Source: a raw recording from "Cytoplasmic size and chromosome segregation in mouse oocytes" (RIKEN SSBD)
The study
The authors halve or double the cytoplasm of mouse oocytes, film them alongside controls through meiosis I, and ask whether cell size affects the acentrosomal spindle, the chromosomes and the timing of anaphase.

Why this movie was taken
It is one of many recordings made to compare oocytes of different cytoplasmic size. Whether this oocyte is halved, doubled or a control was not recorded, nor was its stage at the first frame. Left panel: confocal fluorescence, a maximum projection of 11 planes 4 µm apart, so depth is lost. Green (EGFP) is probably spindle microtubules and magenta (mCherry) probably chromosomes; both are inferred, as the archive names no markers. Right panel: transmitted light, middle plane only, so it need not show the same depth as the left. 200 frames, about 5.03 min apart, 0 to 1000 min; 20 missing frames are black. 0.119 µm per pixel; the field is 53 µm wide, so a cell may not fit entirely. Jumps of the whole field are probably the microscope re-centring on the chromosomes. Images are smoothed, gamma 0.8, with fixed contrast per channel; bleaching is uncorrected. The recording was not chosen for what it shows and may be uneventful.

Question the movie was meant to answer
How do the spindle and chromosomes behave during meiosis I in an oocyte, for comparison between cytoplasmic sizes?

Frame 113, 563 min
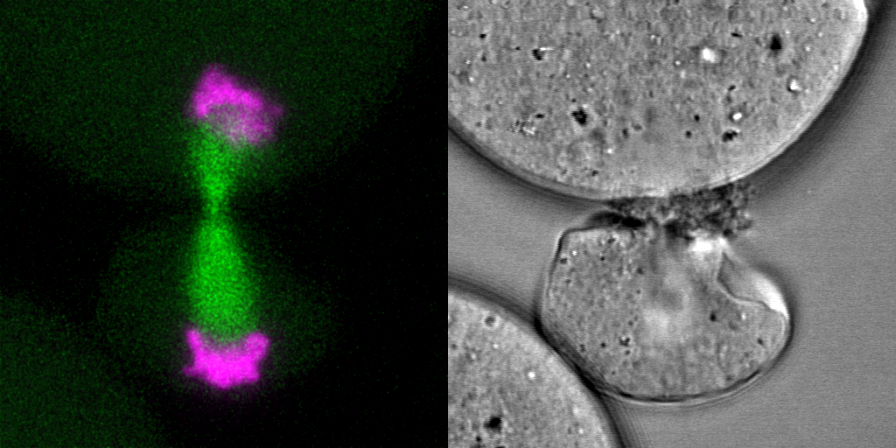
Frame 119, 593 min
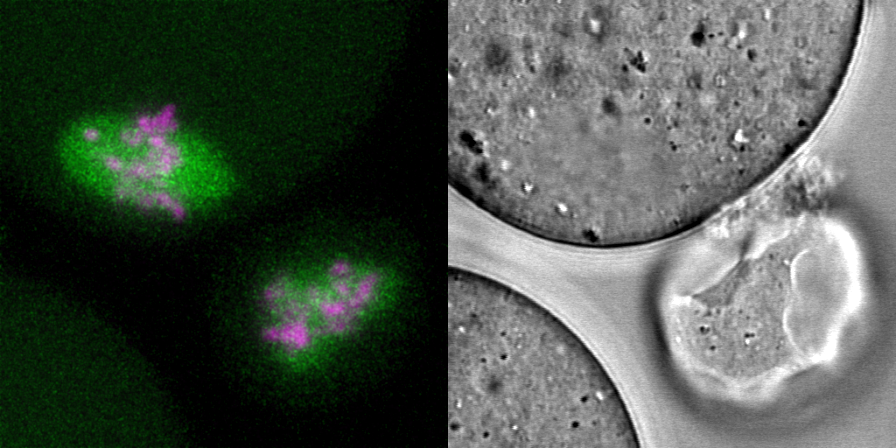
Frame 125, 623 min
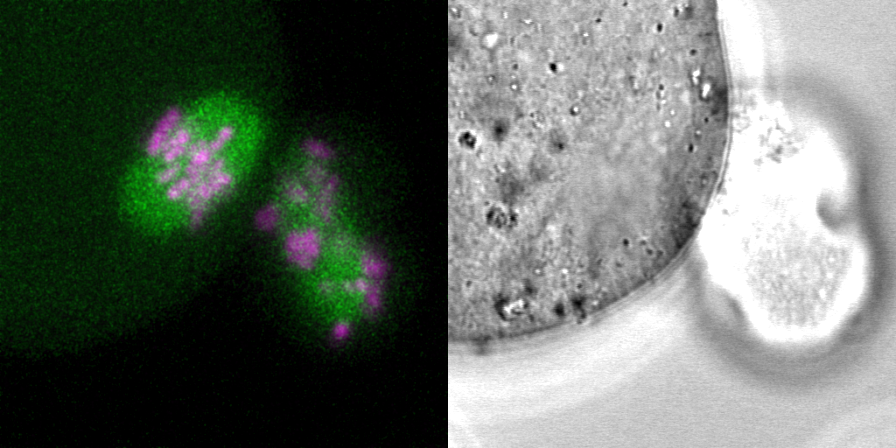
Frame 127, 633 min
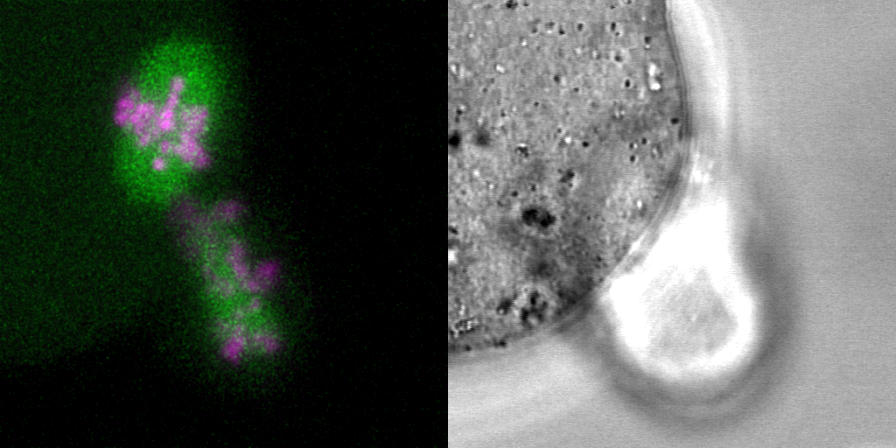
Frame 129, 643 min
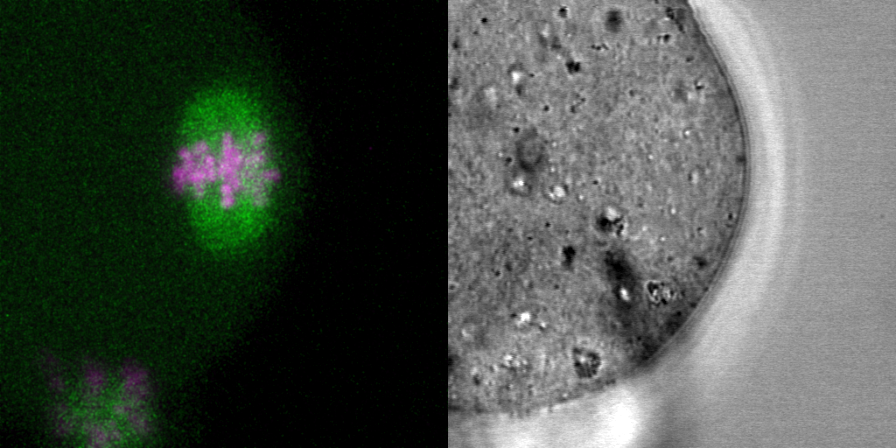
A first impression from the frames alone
Polar body chromosomes disperse along a microtubule strand while the sister oocyte aligns its own. Seen: both homologue sets open into separate bodies as the bridge disappears. The oocyte forms a two-ended spindle and a plate by 613 min. The polar body's chromosomes spread from about 14 to 22 µm along a dimmer strand and form no plate by 633 min. Inference: the two compartments share an M-phase-like return and can polymerise microtubules, but the polar body lacks focused poles, stable attachments or enough cytoplasm. This is a within-cell test of very small cytoplasmic volume, well below what halving gives. The polar body is at least partly out of focus from 623 min, and tilt changes the apparent strand length.

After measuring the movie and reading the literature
Polar body chromosomes spread, alignment not seen
After a mouse oocyte pinched off its small sister cell, both cells rebuilt microtubule arrays; the oocyte soon lined up its chromosomes, while those in this one small sister stayed spread along its array for the roughly 50 minutes before it drifted out of view.

The test that would settle the claim cannot be run: this polar body leaves view about an hour after it separates, and there are no pole, attachment or cell-cycle markers.

A mouse oocyte ending meiosis I casts half of its chromosomes into a small polar body. Here the bridge breaks at 573-578 min; both chromosome masses loosen into separate bodies and each compartment holds a green array. The oocyte shows a plate by 613-618 min. In its one polar body the chromosomes string out from 9 µm to 19-20 µm along the array, their spread along it rising from 1.6 to 6.0 µm, whichever threshold is used. A plate the size of the oocyte's, about 11 µm, cannot look that long at any tilt. The maximum projection hides depth but cannot lengthen a compact set. From 638 min the signal halves as the polar body leaves the volume, so its apparent shrinkage means nothing.

The meaning is weaker than proposed. Of four oocytes, two spread just as widely (20.4 µm in L42, 18.4 µm in L2) and later closed up; the L2 oocyte needed about 100 min to form a plate. Wide spreading therefore does not require a small cell, and 50 min without a plate is not a shown failure. Against that ordinary reading, the other two oocytes never exceeded 13 µm, and this polar body's spread held to the end of the view instead of closing.

Across four polar bodies, all hold arrays around their chromosomes. Two are scattered: this one, and L31's, followed for nearly five hours. L31 is not clean: half of its chromosomes briefly form a central column and its oocyte is also disordered late. One, in L2, holds a band of 14-15 by 5.4-6.4 µm in all ten usable measurements from f128 to f151, though in a splayed array, so it may be a persisting telophase set and not a plate. One, L42, cannot be scored. None of the other three shows the 20 µm rod.

Volume remains possible: by-eye outlines make the two scattered polar bodies the smallest, but with three scorable cases this ordering has a one-in-three chance. Unfocused poles, unstable attachments, too little cytoplasm and poor health are all untested.

The record and abstract do not mention polar bodies; the paper was unreadable. The nearest paper opened, PMC7253481, concerns cytoplasmic support of the second spindle, with no polar body chromosomes in the passages returned. What is left as new is a description of one event, in a collection thin on older polar body work. Scoring unaligned time against polar body volume across the project would decide it.

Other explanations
1. Small volume prevents alignment (first reader). For: transmitted-light outlines, by eye, rank L31 about 18 x 23 µm, main 20 x 27, L2 about 25 x 27, L42 about 28 x 30; the two scattered PBs are the two smallest and the banded one is larger. With three scorable PBs that order arises by chance 1 time in 3. Against: full-sized oocytes also spread to 18-20 µm, so spread itself does not need a small volume. About 30%; cause untested.

2. Tilted ordinary plate. A plate about 11 µm wide (sister oocyte) cannot appear 18-20 µm long at any tilt; excluded for f123-127 unless the PB plate were twice as wide. The L2 PB band reaches 14.8 µm, so PB plates may be wider, but the main PB's long axis lies along its array, not across it. Under 5%.

3. Anaphase-like separation into two groups. Looser clusters at each end at f125-126, but bodies lie between them. About 7%.

4. Dying, leaky or squeezed PB. It changes outline, which could stretch the array; red total is kept to f127. Cannot be excluded; about 20% as contributor.

5. Focus or projection. The maximum projection loses depth, overlaps bodies and can shorten an array; it cannot make a compact set 20 µm long. Explains f128-129 only.

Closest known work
Nearest opened: PMC7253481 (keyword passages only), same laboratory, mouse oocytes: in meiosis II, cytoplasm with upregulated factors supports kinetochore-independent spindle bipolarization. Same: cytoplasm matters for the second spindle. Differs: the passages returned do not describe arrays or chromosomes inside polar bodies. Left as new: live spreading of chromosomes along an array in a first polar body beside its aligning oocyte, as a description of one event.

PMC3179692 (opened, keyword passage): chromosomes induce spindle formation; polar bodies designed for apoptosis. Differs: no first polar body alignment in the passage returned.

PMC3256179 (opened, keyword passages): symmetric meiosis I under raised cAMP. Differs: the passages concern cytokinesis.

PMC4418673 (search result, a check, not opened): oocytes go straight from meiosis I into meiosis II with rapid spindle reassembly; matches the oocyte half.

Recalled, untested: reports that mouse first polar bodies keep condensed chromosomes and a spindle; review PMC3164815 not in the collection.

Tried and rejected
F128-129 as PB re-compaction: red total halves, so rejected. PB area by green threshold: merges with neighbouring cells in most cases; replaced by by-eye transmitted-light outlines, which are not volumes. L31 as a clean 'PB fails, oocyte aligns' case: rejected, its oocyte is also disordered at f180-198. L31 PB as wholly unaligned: narrowed, since at f159-162 about half of the bodies form a central column with several outliers, loosened again by f165-168. L42 PB at f185-200: fragments only in the field. L42 oocyte plate at f138: loose and tilt-dependent (11.9 x 8.4 µm), then 12.2 x 10.5 at f141, so not used as a recovery time; tight plate at f195. Two L2 PB measurements (f143, f149) used wrong masks and were discarded. Ten literature searches; none returned live imaging of chromosome alignment in mouse first polar bodies.

